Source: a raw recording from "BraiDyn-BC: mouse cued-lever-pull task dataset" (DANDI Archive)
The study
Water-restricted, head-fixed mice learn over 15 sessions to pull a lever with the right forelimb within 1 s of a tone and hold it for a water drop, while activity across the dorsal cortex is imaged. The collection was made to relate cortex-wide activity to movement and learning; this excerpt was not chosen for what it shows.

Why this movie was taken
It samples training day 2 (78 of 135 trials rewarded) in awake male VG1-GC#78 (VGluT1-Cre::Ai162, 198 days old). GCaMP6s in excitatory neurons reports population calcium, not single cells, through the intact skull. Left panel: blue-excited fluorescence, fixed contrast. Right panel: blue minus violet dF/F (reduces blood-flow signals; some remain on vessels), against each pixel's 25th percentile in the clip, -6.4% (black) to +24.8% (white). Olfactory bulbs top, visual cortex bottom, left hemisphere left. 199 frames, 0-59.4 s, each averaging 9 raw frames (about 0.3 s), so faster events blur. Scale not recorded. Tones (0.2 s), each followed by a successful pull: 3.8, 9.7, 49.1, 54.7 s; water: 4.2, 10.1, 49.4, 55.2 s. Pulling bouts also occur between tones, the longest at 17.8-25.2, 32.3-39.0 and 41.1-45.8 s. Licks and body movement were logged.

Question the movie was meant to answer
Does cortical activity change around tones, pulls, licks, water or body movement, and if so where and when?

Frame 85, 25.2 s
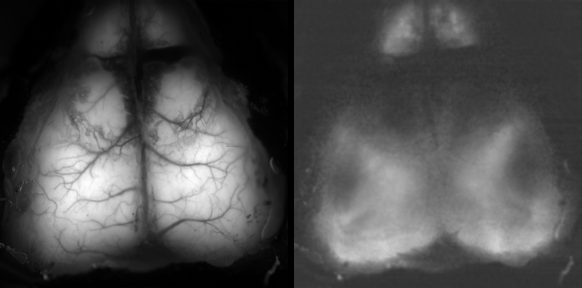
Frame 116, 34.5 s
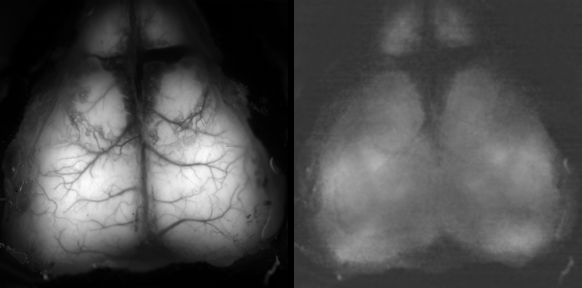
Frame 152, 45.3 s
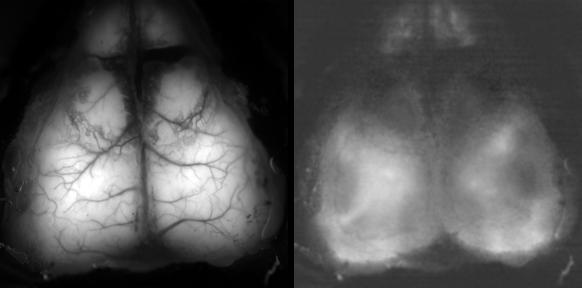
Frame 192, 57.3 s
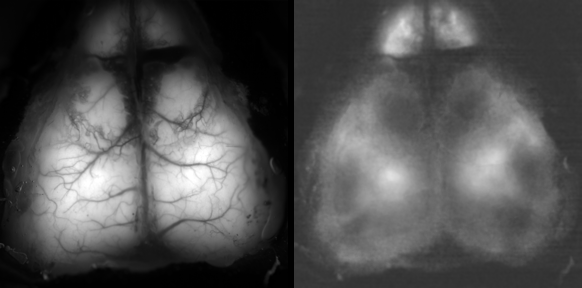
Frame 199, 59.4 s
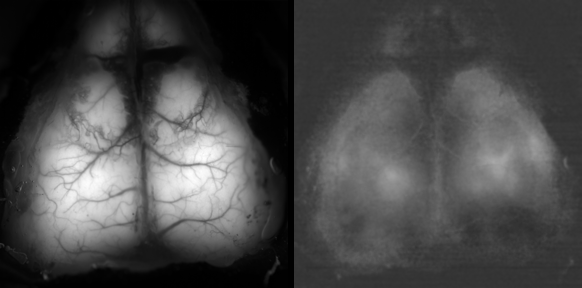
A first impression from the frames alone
Before the third tone the cortex enters a frontal-midline-posterior state with limb somatosensory cortex left as inactive islands. At 47.4 and 49.2 s frontal, midline and posterior cortex are active in both hemispheres, while two well-bounded somatosensory zones stay low. This is not the usual frontal patch on an otherwise dark cortex (compare 27.0 and 54.3 s). It lasts about 2 s. The logged gaps between uncued pulls are otherwise roughly 1-2.3 s (13.6 to 15.8, 16.7 to 17.8, 25.2 to 27.3, 27.6 to 29.5, 30.0 to 32.3, 39.0 to 41.1 s), whereas here the mouse does not pull from 45.8 to 49.2 s. A medial frontal, retrosplenial and parietal-visual network with opposite sensorimotor activity resembles the mouse default-mode-like network. My guess is that it marks active waiting or withholding. If the task requires a pull-free period before a tone (not stated), pre-tone frontal rises would partly be selected by that rule rather than being anticipation.

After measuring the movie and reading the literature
A resting brain map, not a waiting signal
For about two and a half seconds between lever pulls, the front, midline and back of one mouse's cortex stood above the limb-touch patches, but similar maps appear briefly when the same mouse merely rests, so this single long event is not evidence of active waiting.

The test the waiting idea needs, many long pauses aligned to the last pull with pupil and paw video, cannot be run on a one-minute excerpt. What follows rests on one sustained event in one mouse.

Between 47.1 and 49.2 s frontal, midline and posterior cortex are raised in both hemispheres, and limb somatosensory cortex is relatively low. M2, retrosplenial and visual cortex average 8.6, 6.5 and 5.8%, limb 2.6%. Eight consecutive frames meet a joint criterion that one other frame of 199 meets. The blue signal alone shows it, so blood-flow subtraction is not the cause.

Its meaning is smaller than it looks. It is a sequence: visual activity falls from a pulling bout while M2 climbs towards the next pull. Against the clip as a whole visual cortex is merely average (53rd percentile), and limb cortex is near its own median rather than silent. Shifting the frontal trace in time yields as long an overlap in 10% of cases, so chance is not excluded. Against simple overlap, retrosplenial cortex holds 5-8% for 3 s, although it clears in about 1.2 s after other bouts.

Is it waiting? The paper states that a tone comes only after 3-4 s without a pull, and that pulls restart the wait. Pre-tone quiet is therefore selected by rule, and the other three tones also follow long pauses. In absolute signal none of those three contains the pattern. Against my reading, when signals are referred to the clip mean, two of the three show a similar map for 4-5 frames. But so do uncued pauses (26.4-27.3 and 32.1 s), and M2 ramps to 15% before an uncued pull.

Similar maps are visible in both rest recordings of this mouse, without tones or rewards, for one or two frames at r>=0.7. The best correlations, 0.80 and 0.83, are no better than those of control templates from elsewhere in the clip. They show that this map recurs like other ordinary maps, not that it is uniquely matched. The 8-frame version is absent from all five other movies.

I conclude that this is most likely an ordinary pause or rest pattern, once prolonged (about 65%). Pupil-linked arousal or small movements are plausible, untested causes; the authors report retrosplenial and visual traces following pupil size. A default-mode label is not established. The nearest opened paper, PMC9671502, already reports multi-second cortical changes before lockout lever pulls. One long limb-sparing instance is all that remains new. The useful outcome is the caution that pre-tone quiet in this dataset is rule-selected.

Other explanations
These can combine.
1. Active waiting or withholding: about 10%. For: the mouse is still (load 0.5, metadata) in a rule-imposed lever-free period; against the clip mean, similar maps occur in 2 of the 3 other pre-tone pauses. Against: similar maps also occur in uncued pauses (26.4-27.3, 32.1 s) and at rest without a task; the absolute pattern is missing in 3 of 3 other pre-tone pauses, and the second tone has at most one weak frame (r>=0.6 at 9.0 s).
2. Chance overlap of posterior activity and pre-pull frontal ramp: about 30%, not excluded (10% of circular shifts). Against: retrosplenial persistence; visual rises again from 48.3 s, before the pull.
3. Default-mode-like network: about 25%. For: retrosplenial seed maps include a midline frontal strip in the other movies; rest frames show it. Against: outside the event, M2 and retrosplenial are uncorrelated (r 0.08), or opposed after global-signal removal (r -0.77; removal biases towards negative).
4. Arousal or small face/paw movement driving retrosplenial and visual cortex: about 30%, untested. The source says these areas follow pupil dilation.
5. Display or preprocessing: about 5% for the whole event. The baseline choice sets how unique it looks and how dark the islands appear. Averaging 9 raw frames cannot create an event lasting 8 averaged frames but hides faster order. A 60 s excerpt of a 30 min session cannot establish rarity. The violet check is approximate because it is reconstructed from 8-bit panels.

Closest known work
Nearest opened: PMC9671502 (passages read): wide-field calcium before self-initiated lever pulls with a 3 s no-pull lockout. Same: multi-second cortex-wide change in a lever-free wait; limb/motor decrease from 3-5 s before. Differs: averages and decoding; visual cortex least informative; passages read describe no frontal-retrosplenial-visual co-activation. Left as new: one prolonged limb-sparing instance, n=1.
PMC10592480 (passages read): bilateral spontaneous fluctuations at rest, chiefly frontal; frontal-posterior correlation changes with arousal. Differs: wheel running, correlation states.
PMC10764905 (passages read): overlapping calcium networks including medial cingulate and retrosplenial ones. Differs: connectivity only.
PMC12871110 (passages read): cortical motifs including parietal-retrosplenial, and activity before forepaw movement. Differs: Shank3 study.
PMC8285666 (search abstract only, a check, not opened): orofacial cortex suppressed early in a delayed-lick task; cue-evoked.
PMC3220684 (search abstract only, a check, not opened): default-mode-like network in awake rodents by fMRI.

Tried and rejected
Rejected: blood flow as sole cause; simple post-bout decay and two-map mixture (poor fit). Not rejected: chance overlap (10%). Withdrawn: 'near-identical' rest maps as proof from correlation, because control templates do as well; 'absent from all other pre-tone pauses' without naming the baseline. ROIs in other mice were hand-scaled from landmarks, so their counts are approximate; some rank and difference criteria also give scattered hits there. rec_16131055 (no pulls) has 14 scattered strict frames, longest run 4. The PCA test steps its windows by 3 frames and is descriptive, not a significance test.

